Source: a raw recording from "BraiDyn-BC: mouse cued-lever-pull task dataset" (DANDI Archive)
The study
The collection links calcium imaging across the mouse dorsal cortex to behaviour while water-restricted, head-fixed mice learn over 15 sessions to pull a lever after a tone for water. The same mice were also imaged at rest and, after training, under anaesthesia during sensory stimulation.

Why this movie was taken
It is one of many recordings, not chosen for its content. Female VGluT1-Cre::Ai162 mouse VG1-GC#52, 108 days old, awake at rest before the first lever-pull training day; no tones or rewards, lever free to pull. GCaMP6s in excitatory neurons reports population calcium activity, not single cells, through the intact skull. Left panel: blue-excited fluorescence, fixed contrast. Right panel: blue minus violet dF/F against each pixel's 25th percentile in this clip, black -4.5% to white +37.0%; brighter means more active. Some blood-flow signal remains on vessels. Olfactory bulbs are at top, visual cortex at bottom, left hemisphere on the left. The clip is a 59.4 s excerpt, 199 frames, 9 raw frames averaged into each (0.3 s per frame). Motion-corrected by the authors; no bleaching correction by the compilers. Spatial scale not recorded. Logged: lever pull and lick contact at 53.1 s; load-sensor body movement above the session average at 26-30 s and 52-54 s.

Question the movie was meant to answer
How does activity vary across the dorsal cortex at rest, and does it relate to spontaneous movement?

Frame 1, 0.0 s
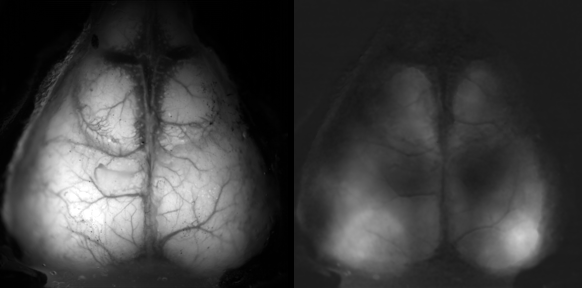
The dorsal cortex of this awake mouse is already active while the animal sits without logged above-average movement, and the activity is concentrated in visual cortex. Excitatory neurons carry GCaMP6s, which brightens when calcium enters through channels opened by spikes and synaptic input; seen through intact skull, each point pools many cell bodies, dendrites and axons. Frontal motor areas lie behind the olfactory bulbs, somatosensory areas for limbs, trunk and whiskers lie behind and lateral to them, retrosplenial cortex flanks the midline, and visual cortex fills the back. Thalamic input, callosal and other cortical connections, and arousal-related neuromodulators normally coordinate these areas, often symmetrically.

Here the posterolateral cortex is raised in both hemispheres, broadly on the left and more tightly and laterally on the right, so the two sides are paired but not mirror-identical. Medial frontal cortex is moderately raised, while a patch of probable limb and trunk somatosensory cortex on each side stays near its own low baseline. With no task stimulus, the visual activity is probably internally generated or arousal-linked, though ambient light or eye movements cannot be excluded. The recording asks how such patterns change at rest and whether spontaneous movement reshapes them. Dark lines are vessels, where blood absorbs light.

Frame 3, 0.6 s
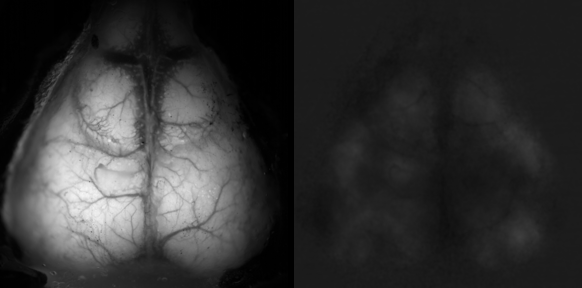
The dorsal cortex drops out of its opening high-activity state within about half a second, with visual cortex falling furthest. Both posterolateral visual patches lose more than half their signal in the first 0.3 s, from about 18% to 8–9% above baseline; by 0.6 s the left is almost at its baseline, while a small focus persists on the right. The raw fluorescence over posterior cortex dims in step, so GCaMP6s emission itself fell. GCaMP6s releases calcium slowly, so a drop this quick suggests that firing fell sharply across many neurons together, probably as recurrent excitation and thalamic drive waned. Blood flow can have added little at this speed.

The decline is not uniform. Frontal motor cortex holds its signal at 0.3 s, and anterolateral bands, probably whisker or face somatosensory cortex, even gain a little on both sides, while the frontal strip beside the midline is already weakening; all have faded to a few percent by 0.6 s. The left limb and trunk patch, low at first, now stands slightly above its surroundings. Activity therefore shifts its balance away from visual areas, without logged above-average movement; these frames do not establish a travelling wave.

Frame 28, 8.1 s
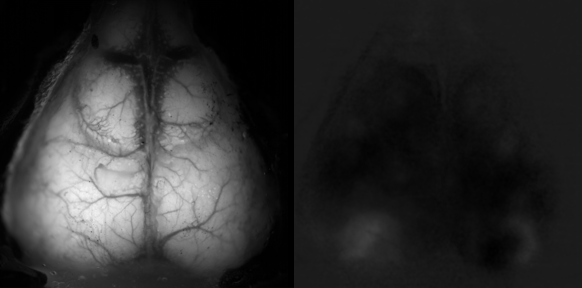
The resting cortex cycles through a series of different area combinations, each gone within a second or so, all without logged above-average movement. Limb and trunk somatosensory cortex rises on both sides from 0.9 to 1.8 s, with a sharper focus in left whisker or face cortex, while frontal motor cortex sinks below baseline by 2.4 s; by 3.0 s most areas are quiet. Paired frontal motor patches and bands along the front and lateral margins of visual cortex follow at 4.2–4.8 s. Visual cortex then bursts on both sides at 5.4 s, to about 14% above baseline and joined by retrosplenial cortex, while limb and trunk cortex stays at its low resting level; by 6.3 s this has collapsed.

A different combination follows at 7.2 s, when frontal motor cortex jumps to about 10% on both sides with left whisker cortex and only weak visual signal. The paired patterns probably reflect callosal links and shared thalamic or neuromodulatory drive, with frontal and visual–retrosplenial networks mostly peaking at different moments. That coupling is loose: at 8.1 s left visual cortex is active, whereas the right has only a weak lateral rim beside a low core, perhaps a higher visual area active without primary visual cortex.

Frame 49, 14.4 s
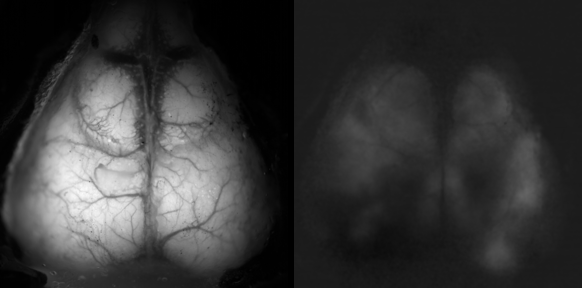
Resting activity swings from a strong visual burst to frontal and lateral sensorimotor cortex, and this time the new state lasts. At 8.4 s visual cortex fires up on both sides, to about 15% on the left and 6% in the right core, while limb and trunk cortex stays at or below its resting level. By 9.0 s the right side is reduced to a raised rim around a low core, supporting the idea that higher visual areas can be active while primary visual cortex is quiet. Both visual cortices then sink below their own baseline from 9.3 s and stay there until about 11.1 s. The raw fluorescence falls too, so firing was probably withdrawn together, though incomplete blood-flow correction could alter the depth.

From 10.2 s left face cortex rises first, and by 11.4 s matched bands join frontal motor cortex to probable face and mouth somatosensory cortex on both sides, with a modest, shorter retrosplenial rise. The bands weaken near 12.6 s, recover, and persist to 14.4 s, spreading backward along the right lateral margin. Left visual cortex regains a small focus near 13.5 s but loses it, whereas the right focus remains. Whisking or jaw movement could drive this without registering as above-average body movement, but the face is not visible here; internally generated activity is equally possible.

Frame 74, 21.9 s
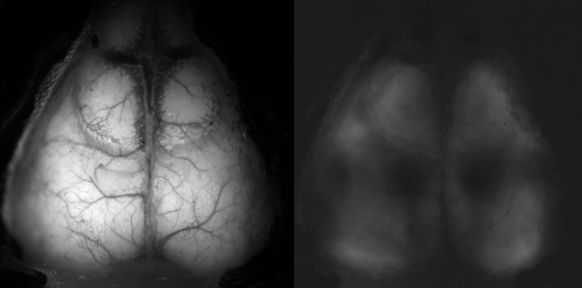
The cortex falls quiet, then rebuilds activity from visual areas until frontal and visual networks are active together. Whisker and frontal motor cortex are still raised on both sides at 14.7–15.0 s, but frontal motor cortex drops to below its baseline by 15.9 s while lateral somatosensory and visual patches outlast it; by 16.8 s little remains beyond small right-sided foci. By 17.4 s paired foci stand in posterior visual cortex, one on the left and two on the right, and they hold their places for more than a second. They are probably local groups recruited through callosal or shared thalamic input.

Visual cortex then broadens its activity, joined by retrosplenial and medial frontal cortex at 20.7 s and most strongly by frontal motor and left face or whisker cortex at 21.6 s, still high at 21.9 s. Frontal and visual–retrosplenial networks can therefore be active together as well as apart. Limb and trunk cortex instead drops on both sides, from about 4% near 19.5 s to its baseline by 21.0 s, perhaps through local inhibition or reduced thalamic drive. An arousal shift could explain this combination; sharp vessel edges at 20.7 s hint at very slight brain displacement, so a small movement below the logged threshold is possible.

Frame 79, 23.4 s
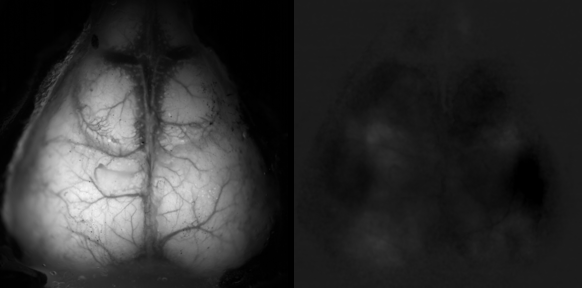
Activity shifts from frontal to visual cortex at the top of this event and then collapses across the dorsal cortex in about half a second. Visual cortex peaks at 22.2 s, at about 14% above baseline and including its right lateral margin; medial frontal and retrosplenial cortex peak with it, whereas frontal motor cortex is already past its maximum. Limb and trunk cortex stays low on both sides. By 22.8 s the surrounding areas have fallen to nearly that level, so the contrast disappears without the limb areas themselves rising. A shared loss of thalamic or arousal drive probably ended the event.

Frontal motor cortex then sinks slightly below baseline, and a deep dip develops in right posterolateral cortex, probably whisker or auditory, with a weaker counterpart on the left. The raw fluorescence there falls by about 7%. Part of that drop is shared with the violet-excited reference, which points to added blood absorption, but more remains after correction, so firing was probably withdrawn as well. Left anterior somatosensory cortex keeps a small focus, so the quiet is not complete. No above-average body movement is logged.

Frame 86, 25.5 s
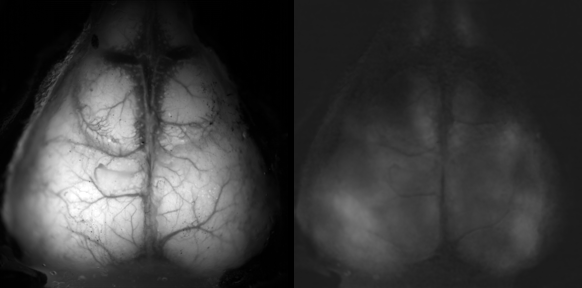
The dorsal cortex leaves its quiet state in two steps, a slow recovery and then a fast rise just before the logged body movement that begins around 26 s. Paired anterior somatosensory foci persist through 24.0 s, while the right lateral dip fills in gradually and is almost gone by 24.9 s; that slow return fits either a vascular response subsiding or firing resuming. By 24.6 s medial frontal cortex, probably secondary motor and cingulate areas, rises modestly along both sides of the midline.

Lateral visual cortex then lifts on both sides at 25.2 s and jumps at 25.5 s, most strongly on the left, as signal rises over most of the cortex except lateral frontal areas. Arousal-related neuromodulators or motor preparation could drive this, but movement below the logged threshold may already have begun, so the order does not establish cause. The olfactory bulbs brighten too, perhaps with sniffing, although the sharp vessel edges suggest that blood flow or brain displacement contributes.

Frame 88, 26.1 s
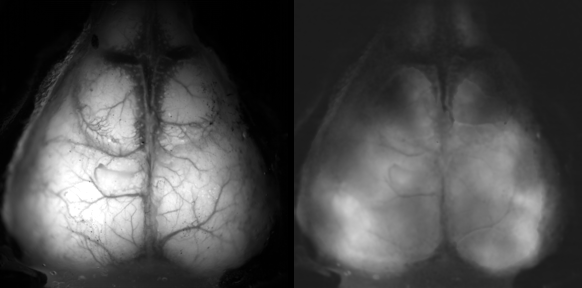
Nearly the whole dorsal cortex is recruited as the logged body movement begins, with excitatory activity climbing modestly by 25.8 s and faster by 26.1 s. Lateral visual cortex stays strongest on both sides, but limb and trunk somatosensory cortex now rises too, including a small focus in the left hemisphere. This area stayed low in the combined event near 22 s, so its recruitment here probably reflects touch and posture signals from the moving body, or motor cortex input, on top of a broad arousal-related drive. Medial frontal cortex also strengthens bilaterally, whereas lateral frontal cortex lags, so the rise is not uniform.

The signal began climbing before 26 s, which favours arousal or preparation preceding movement, though GCaMP6s summation and small unlogged movements blur the order. Newly bright vessel edges on the right and along the midline indicate brain displacement or blood-volume change, but cannot readily explain the broad rise between vessels. The olfactory bulbs do not share this late surge.

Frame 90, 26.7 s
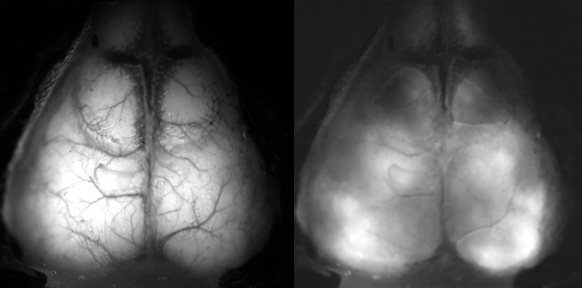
The body movement, now under way, keeps driving excitatory activity up in sensory cortex, while frontal cortex barely follows. Right visual cortex gains most: its rim was already active, and by 26.4 s the signal fills much of the dimmer core, probably as primary visual cortex joins higher visual areas. In other mice, locomotion in darkness activates Vip interneurons that disinhibit visual pyramidal cells (PMC5946730), and cholinergic axons carry a movement-state signal, although activating them alone did not drive local activity (PMC11281783). Visual input therefore need not have changed here, but which of these inputs acts is not shown.

Somatosensory cortex strengthens on both sides, with a focus emerging in right anterolateral cortex, probably forelimb or nearby whisker cortex, and the left limb focus growing. These distinct foci fit my earlier suggestion of touch and posture feedback better than arousal alone, although motor cortex input remains possible. Retrosplenial cortex rises less, and medial frontal cortex has nearly levelled off. GCaMP6s sums successive spikes, so the continuing climb may reflect sustained firing rather than a still-increasing rate.

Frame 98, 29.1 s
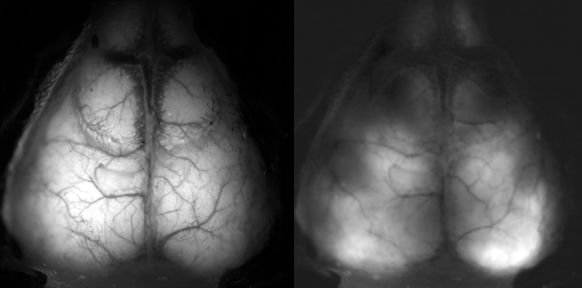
The movement response narrows to limb and trunk somatosensory cortex and visual cortex, while frontal and retrosplenial areas fade. Somatosensory signal peaks on both sides at 27.0–27.3 s, about 30% above baseline. In the right hemisphere the lateral focus then weakens faster than one medial to it, probably forelimb beside hindlimb cortex, so the medial one stands out by 27.9 s although both were active together; feedback from one body part may have outlasted the other. Visual cortex peaks later, around 28.2 s, with the right core now filled in, which strengthens the case that primary visual cortex joined. Both networks decline by 29.1 s, while body movement is still above average but weaker than during the first two seconds. Waning movement could explain this, as could adaptation or inhibition.

Medial frontal cortex falls from the start, so continued movement does not require its signal to stay high. Left lateral cortex, probably whisker cortex, also fades steadily from 26.7 s while limb cortex is still high; running likewise hyperpolarises barrel cortex but depolarises limb cortex in other mice (PMC5883328). Vessels darken progressively over the same period, probably as active tissue draws in more blood; incompletely corrected absorption could exaggerate the retrosplenial and lateral declines.

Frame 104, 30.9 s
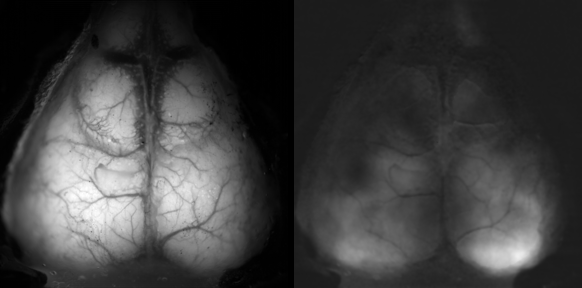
The movement response dies away in limb and trunk somatosensory cortex, while visual cortex dips and then reactivates on the right. Somatosensory signal falls on both sides throughout, before the logged movement ends around 30 s, and about a third of its peak remains by 30.9 s. This fits waning touch and posture feedback as the logged movement weakens, smoothed by the slow release of calcium from GCaMP6s, although adaptation could also have started the decline.

Visual cortex also dims until about 29.7 s, but its right posterior part brightens again to a second peak at 30.3–30.6 s and stays active at 30.9 s; the left only holds level and then fades. Visual activity therefore does not simply follow body movement above the logged average. Lingering arousal, an eye movement or renewed internally generated activity could sustain it, and the asymmetry suggests a local contribution.

Left whisker cortex falls steadily towards its baseline without recovering; its dark patch looks smaller at 30.9 s only because the cortex around it has fallen too. Blood absorption is already easing by then, which favours declining firing over a vascular cause. Retrosplenial signal and the olfactory bulbs fade too.

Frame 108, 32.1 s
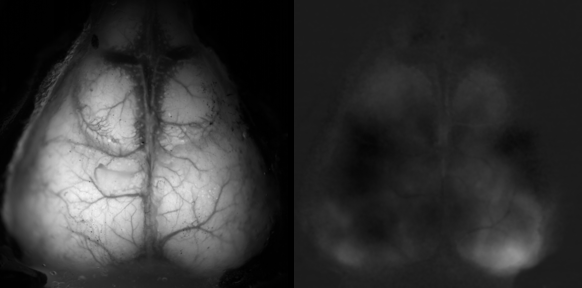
The cortex settles into a post-movement low state, with anterolateral somatosensory cortex sinking below baseline on both sides while small parts of visual and frontal cortex stay active. The low in left whisker cortex first spreads forward at 31.2–31.5 s and then backward as it deepens by 32.1 s; a right counterpart appears by about 31.2–31.5 s and darkens through 32.1 s. A lateral dip also followed the event near 22 s, but that one lay further back and mainly on the right, so the aftermath is not a fixed pattern. The raw fluorescence falls here while blood absorption has already returned to about its resting level, so reduced firing, through feedback inhibition or reduced thalamic drive, is more likely than delayed blood volume.

Limb and trunk cortex loses most of its residue, first on the left. Visual activity contracts to posterior foci, stronger on the right, while left visual cortex beside its focus drops low. Frontal motor cortex rises weakly on both sides from 31.5 s, probably through callosal or shared thalamic drive, without logged above-average movement.

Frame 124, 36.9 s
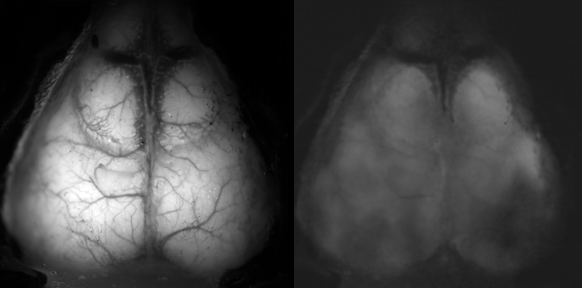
The cortex leaves its post-movement low through alternating area combinations, ending in a broad rise centred on frontal rather than visual cortex. Frontal motor cortex strengthens on both sides by 33.0 s as the first lateral dips shrink. Limb and trunk cortex then stands out as matched low patches, most sharply at 35.4 s, just as visual cortex fills from its posterior rims and retrosplenial cortex brightens. This repeats the combination near 22 s. Averaged over these patches the signal is close to the limb cortex's own baseline, so it is largely left out of the event; local inhibition or missing thalamic drive could do this.

Visual cortex collapses by 36.0 s, leaving low cores on both sides, while frontal and probable face or whisker cortex stay active. By 36.9 s limb cortex has risen to about 9%, near its surroundings, but right visual cortex remains low. No above-average body movement is logged, so limb cortex can recover without it, though the response is far smaller than during movement. Whisking, jaw movement or a shift in arousal could favour the frontal–lateral state, strongest on the right.

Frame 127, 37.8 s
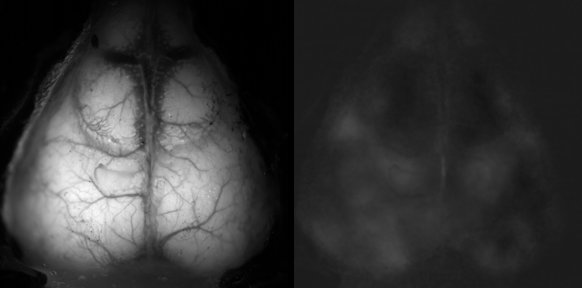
The broad frontal-centred state ends as activity is withdrawn fastest from the areas that led it. Frontal motor cortex and the right face or whisker focus dim by 37.2 s, and by 37.8 s much of frontal cortex on both sides lies below its baseline. The matched timing suggests that callosal or shared thalamic drive was lost, probably reinforced by local inhibition. As after the event near 22 s, delayed blood-volume change could deepen the dip, but probably does not explain the whole rapid fall.

Limb and trunk somatosensory cortex now stands out on both sides, mainly because it falls less than its neighbours rather than through a new surge. Its residue without logged above-average movement shows again that body feedback is not required. Left face or whisker cortex holds a compact focus, left posterior visual cortex stays modestly active, and the right keeps a weak posterior rim around a low core, so local circuits outlast the shared state. The bright midline streak is probably vascular.

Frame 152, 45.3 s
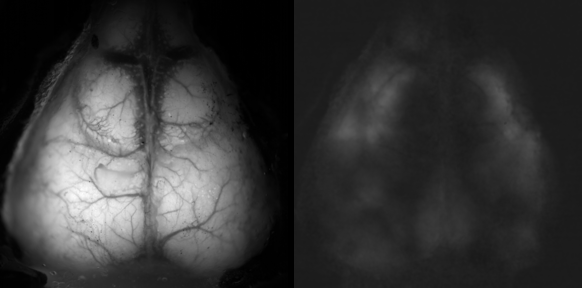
The resting cortex re-engages limb and visual areas, falls quiet, and then moves to frontal and lateral sensorimotor areas. Limb and trunk cortex loses its residue by 38.4 s, as right visual cortex sinks below baseline, and is then recruited afresh on both sides at 39.0–39.3 s, to about 6–7%, with modest visual and retrosplenial signal. Limb and visual cortex can thus rise together without logged above-average movement, if weakly. Most areas fall quiet by 40.2 s, leaving a left whisker or face focus. By 41.4 s paired frontal motor patches brighten, strongest on the left, while visual cortex sinks below baseline on both sides. A small right focus survives within that dip, and visual activity beforehand was only modest, so withdrawn thalamic or recurrent drive probably contributes more than delayed blood flow, though absorption could alter the depth.

Whisker or face foci join the frontal patches on both sides until about 43.5 s, and activity then settles in matched anterolateral bands, probably lateral motor and face or mouth cortex, by 44.1 s; retrosplenial cortex is raised from 42.9 s as the visual dips fill in. The bands persist, weaker, at 45.3 s. A similar order near 10–14 s suggests a recurring network sequence, perhaps linked to unseen whisking or jaw movement.

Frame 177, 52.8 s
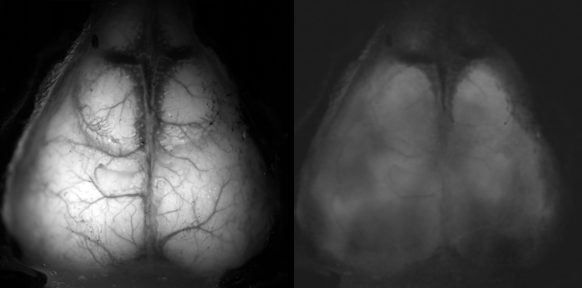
The cortex passes through a bilateral visual burst, a deep quiet and a one-sided visual event, then enters a frontal-led state just before the lever pull and lick contact logged at 53.1 s. At 47.7 s visual cortex is strongly active on both sides while limb and trunk cortex stays at its baseline, again left out as at 22 and 35 s. By 50.1 s signal falls below baseline over much of posterior and lateral cortex, consistent with withdrawn firing or delayed blood volume. At 50.7 s right visual cortex jumps to about 12% while the left core stays at baseline, so callosal pairing can fail and local or thalamic drive must be able to act on one side. Both visual cortices then drop far below baseline at 52.2 s.

Out of that low, frontal motor cortex leaps by about 11% within 0.3 s at 52.5 s, with limb cortex beginning to follow. By 52.8 s nearly the whole cortex has risen, frontal motor areas most and limb somatosensory cortex close behind, with right posterior visual cortex staying low. The earlier movement instead favoured visual cortex while frontal areas lagged, so recruitment probably depends on the action: motor commands for forelimb and tongue, plus body feedback and arousal. The frontal rise precedes the pull, but logged body movement starts around 52 s, so it cannot be called purely preparatory.

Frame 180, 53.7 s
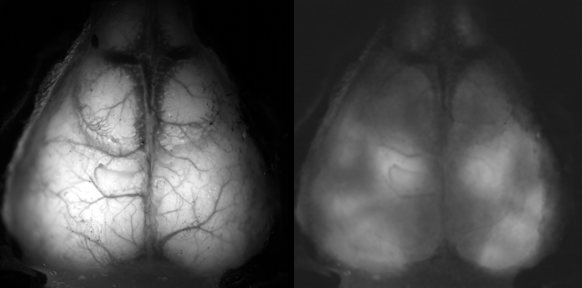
Activity passes from frontal motor cortex to somatosensory and visual cortex as the mouse pulls the lever and makes lick contact. Frontal motor signal fades on both sides from 53.1 s, while limb and trunk cortex, already climbing before the pull, rises by another 6–7% in that first 0.3 s and reaches its maximum of about 22% at 53.4 s, with distinct foci in both hemispheres. This order fits a motor command followed by touch and posture feedback from the limbs, although the early start means that motor input or the preceding body movement also contributes. A band reaching from the right limb area toward the lateral margin may include mouth or whisker input.

Visual cortex keeps climbing to 53.7 s, and its right posterior part goes from very low to among the most active areas, probably through movement-linked arousal. Limb and visual cortex now rise strongly together, as near 27 s, whereas the sharp visual bursts at rest left limb cortex out. The sensory pattern also converges on that earlier movement, so the action-specific difference I proposed is limited to the frontal opening. The response is smaller than the first movement's, about two-thirds in limb cortex and half in visual cortex. Retrosplenial cortex stays comparatively low, and the olfactory bulbs brighten, perhaps with sniffing.

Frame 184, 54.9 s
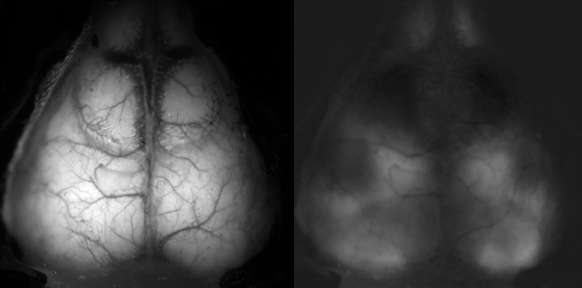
The response to the lever pull contracts to limb and trunk somatosensory cortex and visual cortex, while frontal motor cortex is switched off. Frontal signal falls steadily on both sides and drops just below baseline by 54.9 s, probably as the motor command and its thalamic drive end, with inhibition assisting. Probable whisker cortex also dims, to a lower level on the left, as it did during the first movement. Large vessels now stand out darker across the limb areas and posterior cortex, so rising blood volume could deepen these losses.

Limb and trunk cortex fades only gradually and is still clearly active at 54.9 s. Logged movement is no longer above the session average after 54 s, but over the next two seconds it stays about twice the usual resting level, so the mouse has probably not settled. Continued paw contact or small posture changes can therefore sustain limb input, with slow GCaMP6s decay prolonging it. Right visual cortex dims in its core by 54.6 s while its lateral rim stays active, suggesting that higher visual areas outlast primary visual cortex. The olfactory bulbs stay raised, perhaps with continued sniffing.

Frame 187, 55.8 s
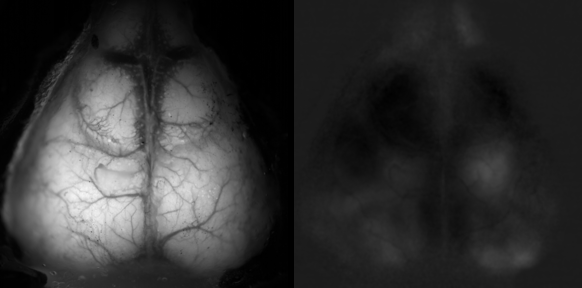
The cortex slides into its post-movement low, and limb and trunk somatosensory cortex lets go unequally on the two sides. The left side fades steadily from about 14% to a faint residue by 55.8 s, whereas the right dims less and keeps a compact focus near 6%. Slow calcium release from GCaMP6s should act alike on both sides, so the difference suggests lingering input to the right hemisphere, perhaps from left-paw contact or posture while the body has not fully settled, or a local circuit that stays active. Visual cortex also fades on both sides, leaving its most persistent focus in the right posterior part.

Frontal motor cortex sinks about 3% below baseline on both sides, left whisker cortex follows by 55.5 s, and retrosplenial cortex falls last. After the earlier movement the lateral dip returned but frontal cortex did not drop this way. Frontal lows of similar depth followed frontal activity at 2.4 and 16.2 s at rest, so this one probably follows frontal recruitment, through inhibition or lost thalamic drive, rather than movement itself. The raw frontal fluorescence falls without matching extra blood absorption, so delayed blood volume explains little of it.

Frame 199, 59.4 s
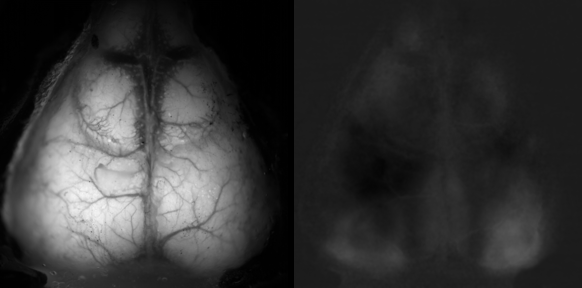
The cortex leaves its post-movement low and returns to resting alternation, ending with visual and retrosplenial cortex active again. Frontal motor cortex refills by about 57 s while whisker cortex stays low on both sides. The left limb and trunk area brightens at 57.0 s until it matches the right, then both fade by 57.6 s. Since no above-average movement is logged, the earlier right-sided persistence need not mean left-paw input; callosal or shared thalamic drive could re-engage both sides.

Activity then passes to paired frontal and lateral areas as visual cortex sinks, most deeply on the left. After a quiet phase at 58.2 s, anterolateral frontal cortex leads at 58.8 s, and visual cortex rises by 59.4 s, more strongly on the right. Left limb and whisker cortex drops meanwhile, probably through inhibition or reduced thalamic drive, but its right counterpart falls much less, so the visual–limb opposition is not always matched. Delayed blood volume could deepen these dips. Movement therefore reshapes patterns that rest also generates.

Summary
The dorsal cortex of this awake mouse never holds one resting state. Excitatory neurons, linked by callosal, corticocortical and thalamic connections and biased by arousal, recruit areas in changing combinations, usually paired across hemispheres. Visual cortex leads at 0.0 s and collapses by 0.6 s; frontal motor cortex leads at 7.2 s; frontal and lateral sensorimotor areas dominate at 11–14 s and 41–45 s. Sharp bilateral visual bursts at 5.4, 8.4, 22, 35 and 47.7 s leave limb and trunk cortex near its baseline, and one visual event, at 50.7 s, is confined to the right.

Around the first logged movement (26–30 s), activity starts rising at about 25.2 s, spreads across most of the cortex, then narrows to limb and visual areas before fading. Around the lever pull and lick contact (53.1 s), frontal motor cortex leaps at 52.5 s and is strongest at 52.8 s, then limb and visual cortex take over by 53.7 s. Low states follow large events at 23.4, 32 and 55.8 s, probably through reduced drive or inhibition; blood absorption adds to the first but had recovered at 32 s. Resting alternation returns by 59.4 s.

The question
The movie answers the question partly. It clearly shows varied activity without logged above-average movement: visual cortex at 0.0 and 8.4 s, near-quiet with a right lateral dip at 23.4 s, and anterolateral bands at 45.3 s. Movement is associated with broad recruitment and joint limb and visual activity (26.1–28.2 s; 53.7 s), unlike the sharp resting visual bursts. Across the clip, body movement tracks limb cortex most closely (correlation about 0.9), visual cortex less (0.8) and frontal motor cortex weakly (0.3), though the first movement dominates these values. Resting visual bursts reach about 14–18%, half the first movement's 35–37% but similar to the lever pull's. The relation is still loose: activity rises before the first logged movement, and right visual cortex reactivates as it ends (30.3–30.9 s). Two movement periods in one mouse, an unseen face, movement logged only as two-second averages and residual blood signal prevent a claim about cause or reliability.

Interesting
1. Limb and trunk cortex stays near baseline when visual cortex bursts at rest (5.4, 8.4, 22, 35, 47.7 s), but rises with it during movement. Their correlation is about 0.3 at rest and 0.9 around movement. This is weak coupling rather than true opposition, because small joint rises also occur at rest (37.2, 39.3 s). Two other mice at rest show looser coupling at rest than around movement too (about 0.6 against 0.9), including large visual bursts without limb cortex. Thalamic gating or local inhibition may switch with behavioural state. I am fairly sure of the pattern and unsure of the mechanism. Thalamic recording or silencing would test it.

2. Lateral cortex dips below baseline after large events (23.4, 31–32, 55.5 s), but not always in the same place: posterolateral on the right at 23.4 s, anterolateral on both sides at 32 s. At 32 s the raw fluorescence fell after blood absorption had recovered, which favours suppressed firing; at 23.4 s absorption contributed. Running hyperpolarises barrel cortex in other mice (PMC5883328), a possible relative of the movement-linked whisker decline. Electrodes combined with blood-volume imaging, or a calcium-insensitive fluorophore, could separate the causes.

3. Posterior visual rims can stay active around a low core (9.0, 33.9, 54.6 s), perhaps higher visual areas active without primary visual cortex. Confidence is low to moderate because area borders are inferred. Retinotopic mapping in the same mouse, with pupil and eye tracking, would test this.

